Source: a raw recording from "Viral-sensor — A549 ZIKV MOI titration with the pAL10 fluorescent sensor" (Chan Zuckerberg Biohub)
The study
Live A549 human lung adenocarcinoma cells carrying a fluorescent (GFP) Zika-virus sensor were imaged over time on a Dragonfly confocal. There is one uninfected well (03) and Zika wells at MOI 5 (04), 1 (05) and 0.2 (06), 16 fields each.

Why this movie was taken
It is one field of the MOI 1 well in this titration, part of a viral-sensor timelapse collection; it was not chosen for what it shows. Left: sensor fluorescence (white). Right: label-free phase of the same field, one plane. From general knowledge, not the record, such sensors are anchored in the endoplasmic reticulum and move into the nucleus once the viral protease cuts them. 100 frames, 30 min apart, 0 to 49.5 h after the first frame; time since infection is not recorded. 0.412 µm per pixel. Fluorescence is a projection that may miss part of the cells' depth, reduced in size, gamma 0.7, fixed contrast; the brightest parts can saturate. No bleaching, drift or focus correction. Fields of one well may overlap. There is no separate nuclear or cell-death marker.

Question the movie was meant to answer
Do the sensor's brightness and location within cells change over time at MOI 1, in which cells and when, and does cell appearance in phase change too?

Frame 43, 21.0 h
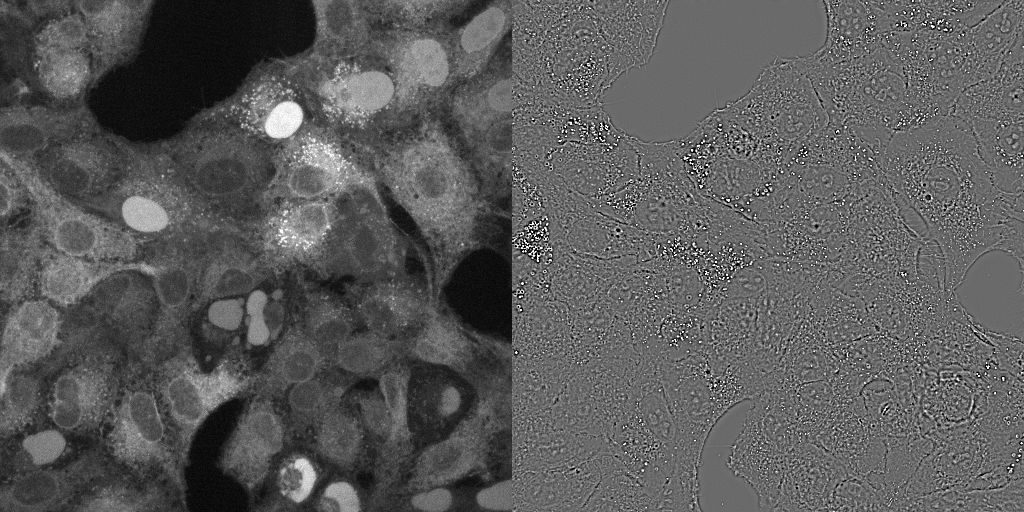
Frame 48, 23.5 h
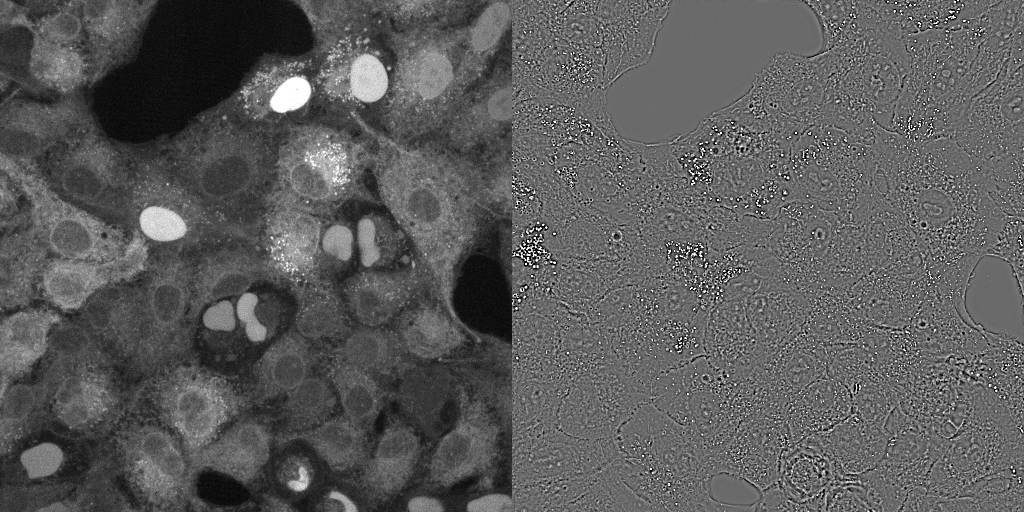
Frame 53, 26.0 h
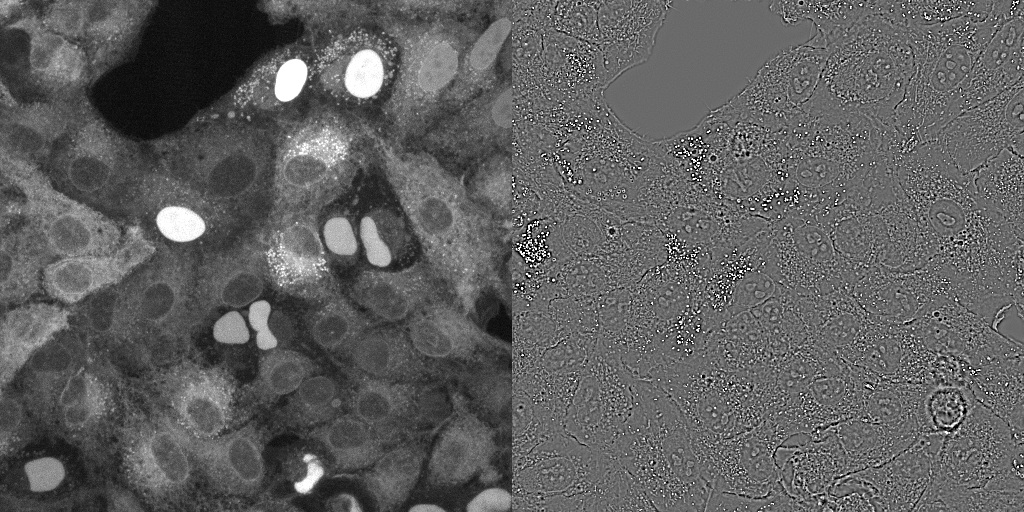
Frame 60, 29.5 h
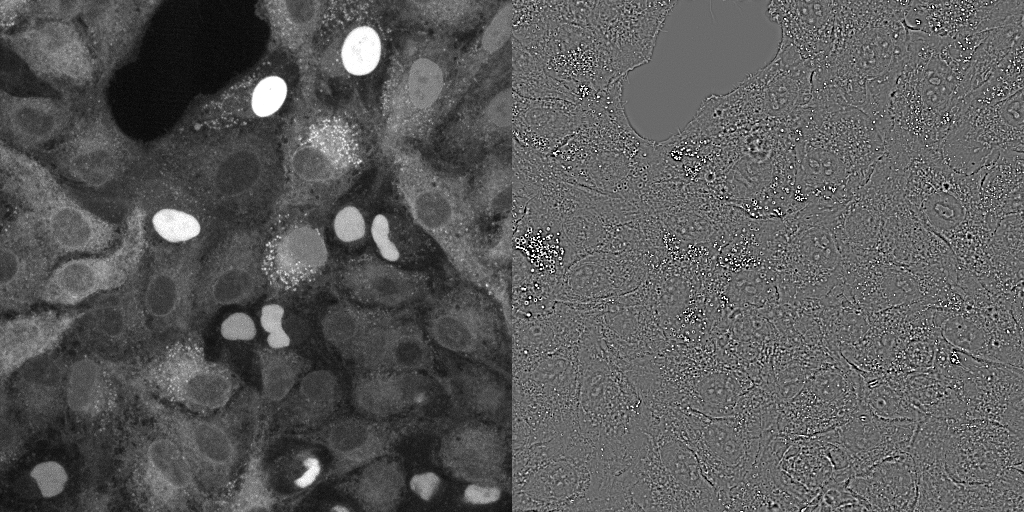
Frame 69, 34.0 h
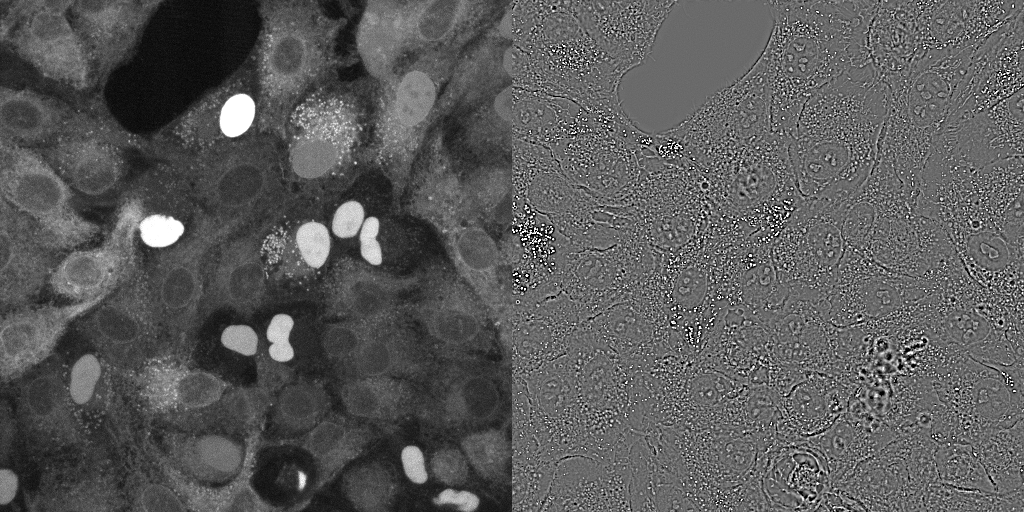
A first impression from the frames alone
A strongly switched cell disperses its nuclear GFP and refills two nuclei that never separate, then both fragment together. Seen: the single GFP-filled nucleus has a sharp cleft at 19.5 h. At 21.0 h GFP is spread through an angular, still fairly flat cell with no obvious rounded phase body. By 22.5 h two GFP-filled nuclei lie in one sensor-poor area. They stay side by side for about 21 h and break into globules together at 44.0 h. Inference: mitosis with failed or incomplete abscission is most likely. The weak rounding and the cleft, present at least 1 h before dispersal, leave open an envelope rupture with nuclear splitting and resealing. Either reading means infection-linked sensor release can coexist with major nuclear remodelling and probable binucleation.

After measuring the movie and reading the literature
A sensor-switched Zika-infected cell goes through mitosis
A lung cell whose Zika sensor had already moved into its nucleus went through mitosis, spilled the sensor and reloaded it into two daughter nuclei within about 1.5 to 2 hours; whether the two nuclei, which stayed side by side until they died, lay in one cell or two cannot be settled from this movie.

First, what could not be tested: there is no chromosome, membrane or midbody marker, frames are 30 min apart, and no uninfected division rate was measured. So binucleation, and any role of infection in it, stay undecided.

A cell just right of the two bright daughters had already switched: its nucleus was filled with GFP by about 16.5-17 h. At 19.5 h a thin notch appears on one side of the nucleus and shrinks to a small fold by 20.5 h; there is no leak. At 21.0 h the GFP is spread through the cell, with a central zone that excludes it. At 21.5 h phase shows a retracted, sharply bounded body with retraction fibres and a central refractile structure, so rounding did occur. At 22.0 h there are two lobes with a furrow, and at 22.5 h two small filled nuclei. Local peak GFP falls by nearly half for three frames and then recovers. The two nuclei together regain the parent's nuclear signal by 23.0 h and exceed it at 24.0 h. This is what an unanchored, nuclear-targeted GFP should do when the envelope opens and re-forms (inference). A second switched cell, in another field of this well, does the same, and its daughters end up clearly apart. So 2 of 2 such events found fit mitosis, and 1 of those 2 demonstrably completed division.

For one binucleate cell: the nuclei stay 11-15 um apart, come to touch, appear to share one cytoplasm and outline late on, and fragment together in one blebbing mass. Against it: an early furrow and gap, a grey zone on each outer side, a phase line between the nuclei at 26.5 h, and a drifting concentration ratio. A neighbouring pair, seen dividing at 11.5 h before it switched, also kept contact for many hours before separating to 33 um; one sister died near 44 h and the other survived to the end. Local deaths were clustered, so the shared death time is weak evidence. I put binucleation at about 45%.

The projection could make two apposed or overlapping cells look like one cytoplasm, and touching nuclei may only overlap in depth; phase is a single plane. Neither readily produces the dispersal, rounding and two refilled nuclei. The fixed disc also catches neighbouring signal.

Indented and lobed nuclei are common in infected cells, notably at MOI 5, so the notch needs no rupture. The nearest opened paper, PMC5850402, describes a similar A549 sensor and suggests studying mitosis with it; abnormal mitoses are known in Zika-infected neural progenitors. The finding is ordinary mitosis in a switched cell.

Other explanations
A. Complete division, daughters staying tightly apposed: about 50%. For: furrow at 22.0 h, separate perinuclear zones, phase line at 26.5 h. The neighbouring pair, seen dividing at 11.5 h before it switched, stayed about 12-16 um apart to frame 68 and then separated to 33 um, so hours of contact do not mean binucleation. Shared death time is weak evidence: the bright left neighbour and one sister of that pair were also lost between frames 88 and 91, so deaths were clustered. Against: apparent single outline and single dying mass.
B. Interphase envelope rupture, nuclear splitting and resealing: about 3%. Against: rounding, chromosome-like exclusion zone, furrow. The cleft adds little: indented and lobed nuclei are common in infected cells here. It could be a prophase fold or such an indentation.
C. Focus, drift or frame artefact: under 2%. Neighbouring nuclei persist through frames 42-46.
D. Infection caused any division failure: cannot tell; one undecided cell, no control rate.

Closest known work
Nearest: PMC5850402 (opened at keyword passages): ZIKV-NLS-GFP reporter in A549 and Huh7 cells, live imaging of nuclear translocation and time to death. Same: cleavage-released nuclear GFP followed to death. Differs: the passages read only propose using it to study mitosis. Left as new: an example of the switched signal going through mitosis, which is expected behaviour.
PMC5180086 (opened at keyword passages): live H2B imaging of Zika-infected neural progenitors; multipolar spindles, lagging chromosomes, micronuclei, death of progeny, polyploidy, more abnormal mitoses than mock. Same: infection with abnormal division. Differs: other cell type, no protease sensor; binucleation and cytokinesis failure did not appear in the matched passages.
PMC9640912 (abstract only): protease-cleaved dual reporter for dengue in live cells; same principle, different aim.
PMC13517270 (keyword search returned no match; abstract opening): Zika replication compartment beside the nucleus; a possible identity of the grey zones, untested here.
PMC4891019 (abstract only): abscission failure and cytokinesis regression after asbestos; same possible end state, different cause.

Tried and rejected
Automatic loss-then-two detector: it recovers the target cell (frame 42), but the hits inspected in other movies were no switched-cell division, and it missed the clear one in field_0_5_003000, found by eye. Its counts are not used as rates. Nuclear ratio as a test of shared cytoplasm: near 1 (0.87-1.12) against 1.22-1.31 in the neighbouring separate sisters, but it drifts, and deformation and projection affect it. Simultaneous death as proof of one cell: rejected, since nearby cells die within 1-1.5 h. Strict conservation of nuclear GFP: rejected, since the sum overshoots by 24.0 h. Weak rounding as evidence against mitosis: rejected. Mitosis in uninfected cells not scored.

